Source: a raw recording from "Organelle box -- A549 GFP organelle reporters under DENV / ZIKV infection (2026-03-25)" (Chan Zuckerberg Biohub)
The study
Live A549 human lung adenocarcinoma cells, each well carrying one GFP-tagged marker (NPM1, H2BC21, ACTB, SLC3A2 or G3BP1), were imaged in 3D every 6 h on a spinning-disk confocal in two uninfected wells, one Dengue-virus well and one Zika-virus well.

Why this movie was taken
It is one of 9 G3BP1 fields from the Zika well (D5), part of a collection comparing organelle reporters with and without infection; it was not chosen for what it shows. Left panel: GFP-tagged G3BP1, a marker for stress granules. Right panel: label-free phase of the same field, one plane, reconstructed from brightfield. Four frames, at 0, 6, 12 and 18 h after filming began, which was a few hours after virus was added; exact delay and dose are not given. 0.353 µm per pixel. GFP is a maximum projection that may miss part of the cells' depth, reduced in size, gamma 0.7, fixed contrast; the brightest parts can saturate. No correction for bleaching, drift or focus was added. No channel reports which cells are infected, and cells can move, divide or detach unseen between frames. Fields of one well may overlap and are not independent replicates.

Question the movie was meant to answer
Do the distribution and brightness of G3BP1, and the shape and number of the cells, change over 18 h in a Zika-exposed well, and do cells differ from one another?

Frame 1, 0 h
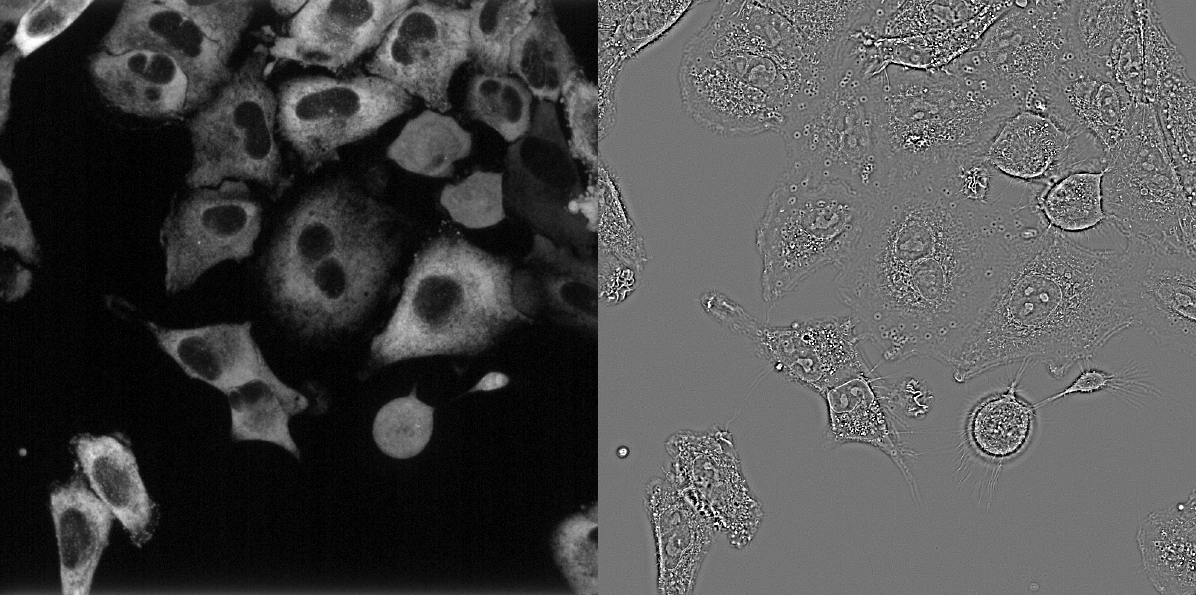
These A549 cells keep G3BP1, an RNA-binding protein, dispersed in the cytoplasm, ready to condense. In other work, when stress stalls translation, ribosomes run off mRNAs and the exposed RNA binds G3BP1, driving it into stress granules. Zika virus makes its RNA and proteins at ER membranes in the cytoplasm, and its double-stranded RNA can trigger that arrest. Yet flaviviruses often suppress granule assembly, and Zika capsid is reported to bind G3BP1, so infection need not produce granules. The series asks which outcome appears, and in which cells.

Now, a few hours after virus was added, most cells look unstressed by this measure: G3BP1 fills the cytoplasm finely and is excluded from nuclei, with no obvious large granules. A few tiny puncta at the margin of one well-spread cell are too sparse to call a stress response. Cells already differ in G3BP1 level, and one large, flat cell has two nuclei. A spherical cell held by retraction fibres shows G3BP1 throughout with no nuclear void, as do two compact cells above it. The sphere is probably mitotic, its nuclear envelope dissolved, but cytoplasm projected over a nucleus, or early detachment, could look similar. Infection status is unknown for every cell.

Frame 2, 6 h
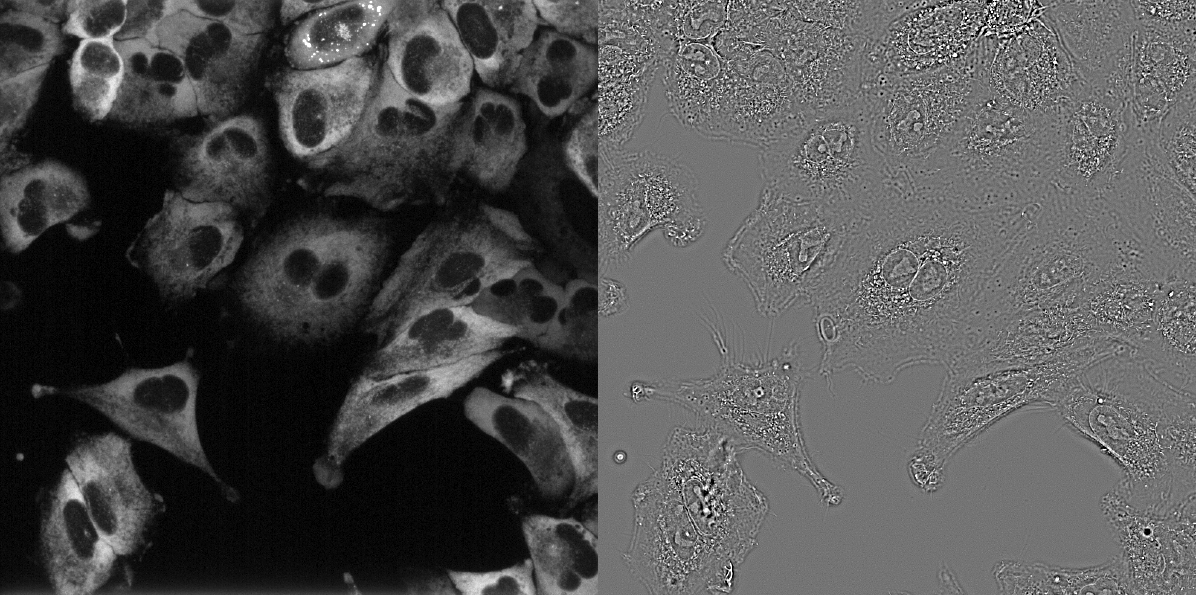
One cell in the crowded cluster has now condensed G3BP1 into some fifty bright puncta around and over its nucleus, the pattern expected of stress granules. Its neighbours, like nearly all cells here, keep G3BP1 finely dispersed, apart from isolated single specks of a kind that uninfected cells also show. Either the trigger or the threshold for responding therefore differs from cell to cell. Infection could do this, through viral double-stranded RNA activating PKR, which phosphorylates eIF2α and stalls translation. Damage or other stress in a single cell would look the same, and the 6 h gap hides when assembly began. Diffuse G3BP1 elsewhere does not mean uninfected, since flaviviruses can block granule assembly.

The population still looks active. The sphere and both compact cells are gone, and flattened cells with clear nuclear voids occupy the region around them. That fits completed mitosis, though migration or detachment remains possible. Elongated cells now extend where one broad cell lay, while the binucleate cell persists, still spread and granule-free. Widespread rounding or cell loss is not evident.

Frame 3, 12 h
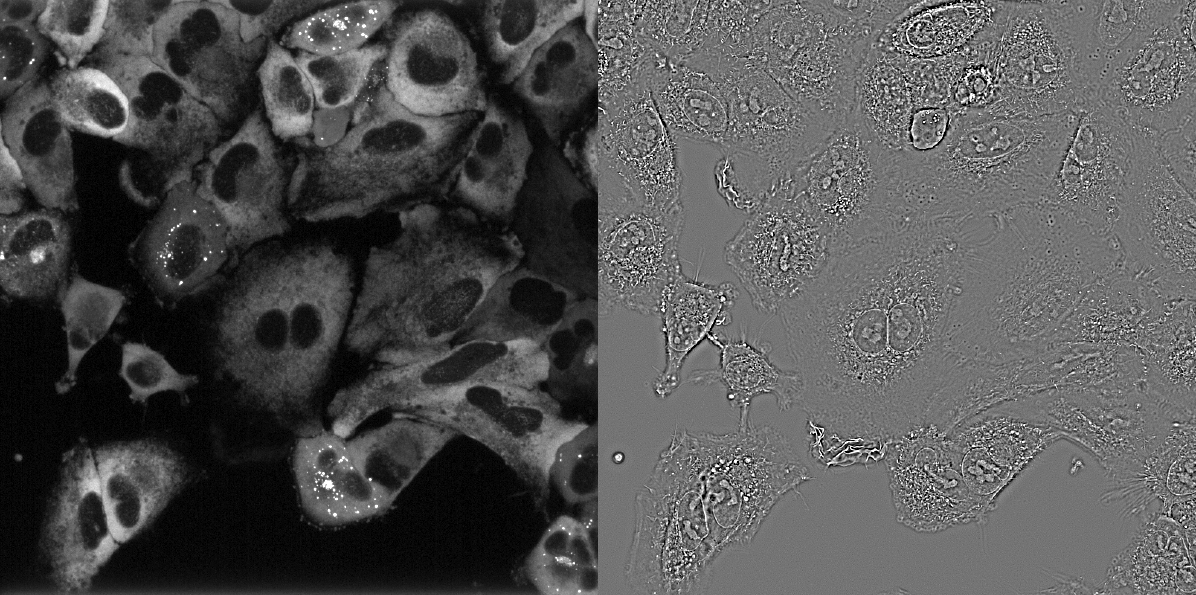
G3BP1 condensation now appears in about eight cells scattered across the field, so more cells are crossing the threshold for stress-granule assembly. The first granule-bearing cell still has its puncta; they either lasted or dissolved and re-formed between frames. Assembly differs between cells: one has many small granules around its nucleus, another, low in the field, has coarse ones with a large clump between its nuclear voids, and a few hold only scattered dots. Diffuse G3BP1 remains in these cells, so only part of the pool has condensed.

Granule-bearing cells directly touch cells with smooth G3BP1, including the unchanged binucleate cell. Uninfected cells filmed the same way form no such granules at this time, which argues against imaging or handling as the cause. In A549 cells, Zika drives PKR-dependent eIF2α phosphorylation mainly after 12 h of infection (PMC10653888), so a delayed, cell-by-cell onset fits; without an infection marker that remains a guess.

Most granule-bearing cells stay spread, so condensation is not simply a sign of detachment. One exception, in the crowded cluster, is a shrunken, vesicle-filled cell with fine puncta squeezed between neighbours; a rounded body with almost entirely smooth G3BP1 lies close by, perhaps a bleb or cell remnant. Two small cells now lie near where one spread cell was, possibly its daughters.

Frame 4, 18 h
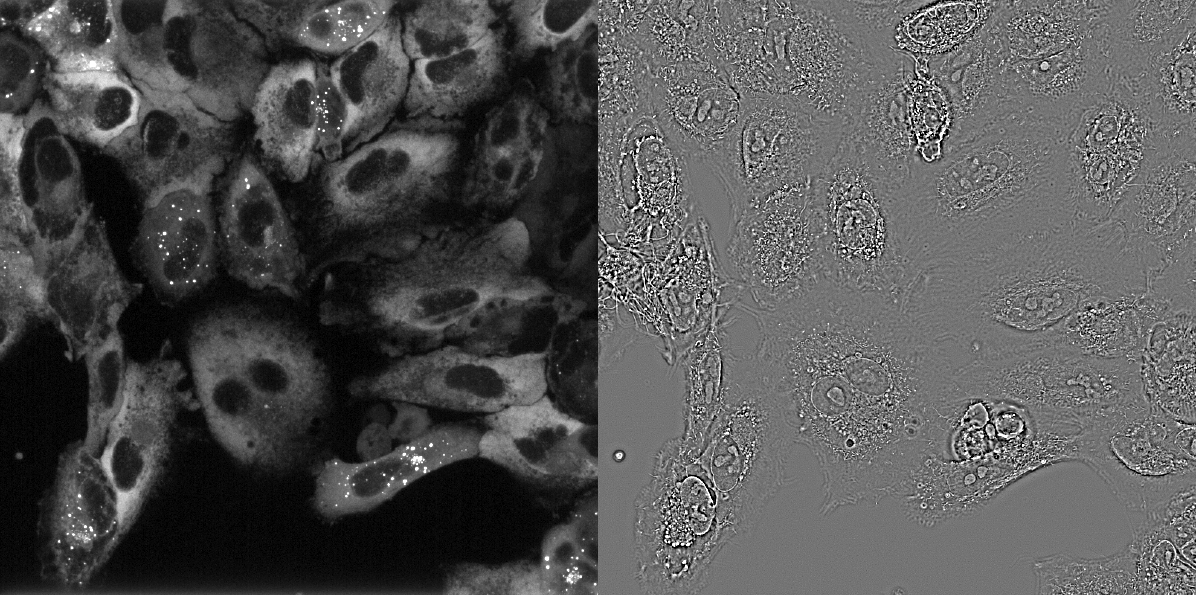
More cells condense G3BP1: at least nine now hold clear granules, including three in places where cells were smooth at 12 h. One lies beside the granule-bearing cell above the binucleate cell, one is the outer member of the pair at the edge of the open area, and one is a cell with strong G3BP1 signal at the upper edge of the layer. Several earlier granule-bearing cells appear to keep theirs, suggesting sustained or repeated translational arrest. In the one above the binucleate cell, granule number is about the same, near thirty, with slightly wider spacing, so there is no clear sign of fusion.

The binucleate cell stays essentially diffuse, with only a single speck, and many others remain smooth. They may be uninfected, slower to respond, or infected with granule assembly blocked.

A few cells are failing. A shrunken, dark-edged cell in the crowded cluster carries bright granules and a bleb at its end, so granules can accompany collapse, although most granule-bearing cells remain spread. A cluster of rounded, blebbed bodies with weak, granule-free G3BP1 now sits against the elongated granule-bearing cell, probably remains of a dying cell. The smooth neighbour that touched that cell at 12 h can no longer be found, making it the likeliest source, so death may not need visible granules. The two small cells are no longer isolated; they may have moved toward neighbours or detached. Most of the layer stays attached.

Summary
G3BP1 stays dispersed until stalled translation exposes mRNA, which binds it and drives stress-granule assembly. Zika double-stranded RNA can cause that stall through PKR, although flaviviruses often suppress granules. At 0 h these A549 cells held G3BP1 finely spread in the cytoplasm, with no clear large granules. By 6 h one cell in the crowded cluster had condensed it around the nucleus. About eight cells had done so by 12 h, and at least nine by 18 h, while many of their neighbours stayed smooth. Some granule-bearing cells seem to keep granules across frames, but 6 h gaps cannot separate persistence from repeated assembly. Diffuse G3BP1 remained alongside the granules, so condensation was partial. Meanwhile the cells kept spreading, moving and elongating. Three compact or rounded cells present at 0 h were gone by 6 h, possibly after mitosis. A shrunken granule-bearing cell was present at 12 h and one in the same cluster at 18 h, when granule-free remains of a probably dying cell also appeared. The pattern fits infection reaching a threshold cell by cell, and PKR-dependent eIF2α phosphorylation in Zika-infected A549 cells is similarly late (PMC10653888), but the cause is inferred.

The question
Largely answered for distribution. G3BP1 is diffuse at 0 h, granular in one cell at 6 h, in about eight at 12 h and at least nine at 18 h. Cells differ strongly, since touching neighbours can be granular or smooth. Three uninfected fields from two wells show only small isolated specks and no cell packed with bright granules through 18 h, while two other fields of the Zika well show the same kind of rise. Granules therefore go with the Zika well, but it is one well, and without an infection marker no single cell can be called infected. Diffuse brightness changes little: the median over cell-covered area falls by about a fifth, against changes from an 11% fall to a 12% rise in uninfected fields, and flatter spreading could explain it. The binucleate cell does not dim, which argues against strong bleaching. Shapes change, but most granule-bearing cells stay spread. Cell cover rises from about 37 to 58% of the field, as it also rises in uninfected fields, so there is no obvious net loss; exact numbers are uncertain because cells cross the field edge.

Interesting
First, the large binucleate cell stays essentially granule-free for 18 h while touching or lying near cells that condense G3BP1. Large size or several nuclei do not by themselves protect, because a large cell with several nuclear voids in another field of this well stays free of scattered granules until 12 h and is packed with them at 18 h. The cell here may be uninfected, late, or blocking assembly. The observation is firm, the cause a guess; staining for double-stranded RNA and viral envelope protein would test it.

Second, the close pair at the edge of the open area is smooth until 12 h, then only one shows granules at 18 h. If they are sisters, similar origin does not fix the response. Their identity and kinship are only moderately secure; imaging every 10 minutes with lineage tracking would settle this.

Third, granules and cell collapse are only loosely linked. Most granule-bearing cells stay spread, one at 18 h is shrunken and blebbed, and the likeliest source of the granule-free remains is a cell that was smooth at 12 h. Granules could come before death in some cells, or arrest and death could be separate outcomes of one stress. The examples are few and identities across gaps unsure; fast imaging with a translation reporter and a death dye, with and without PKR, would distinguish these.

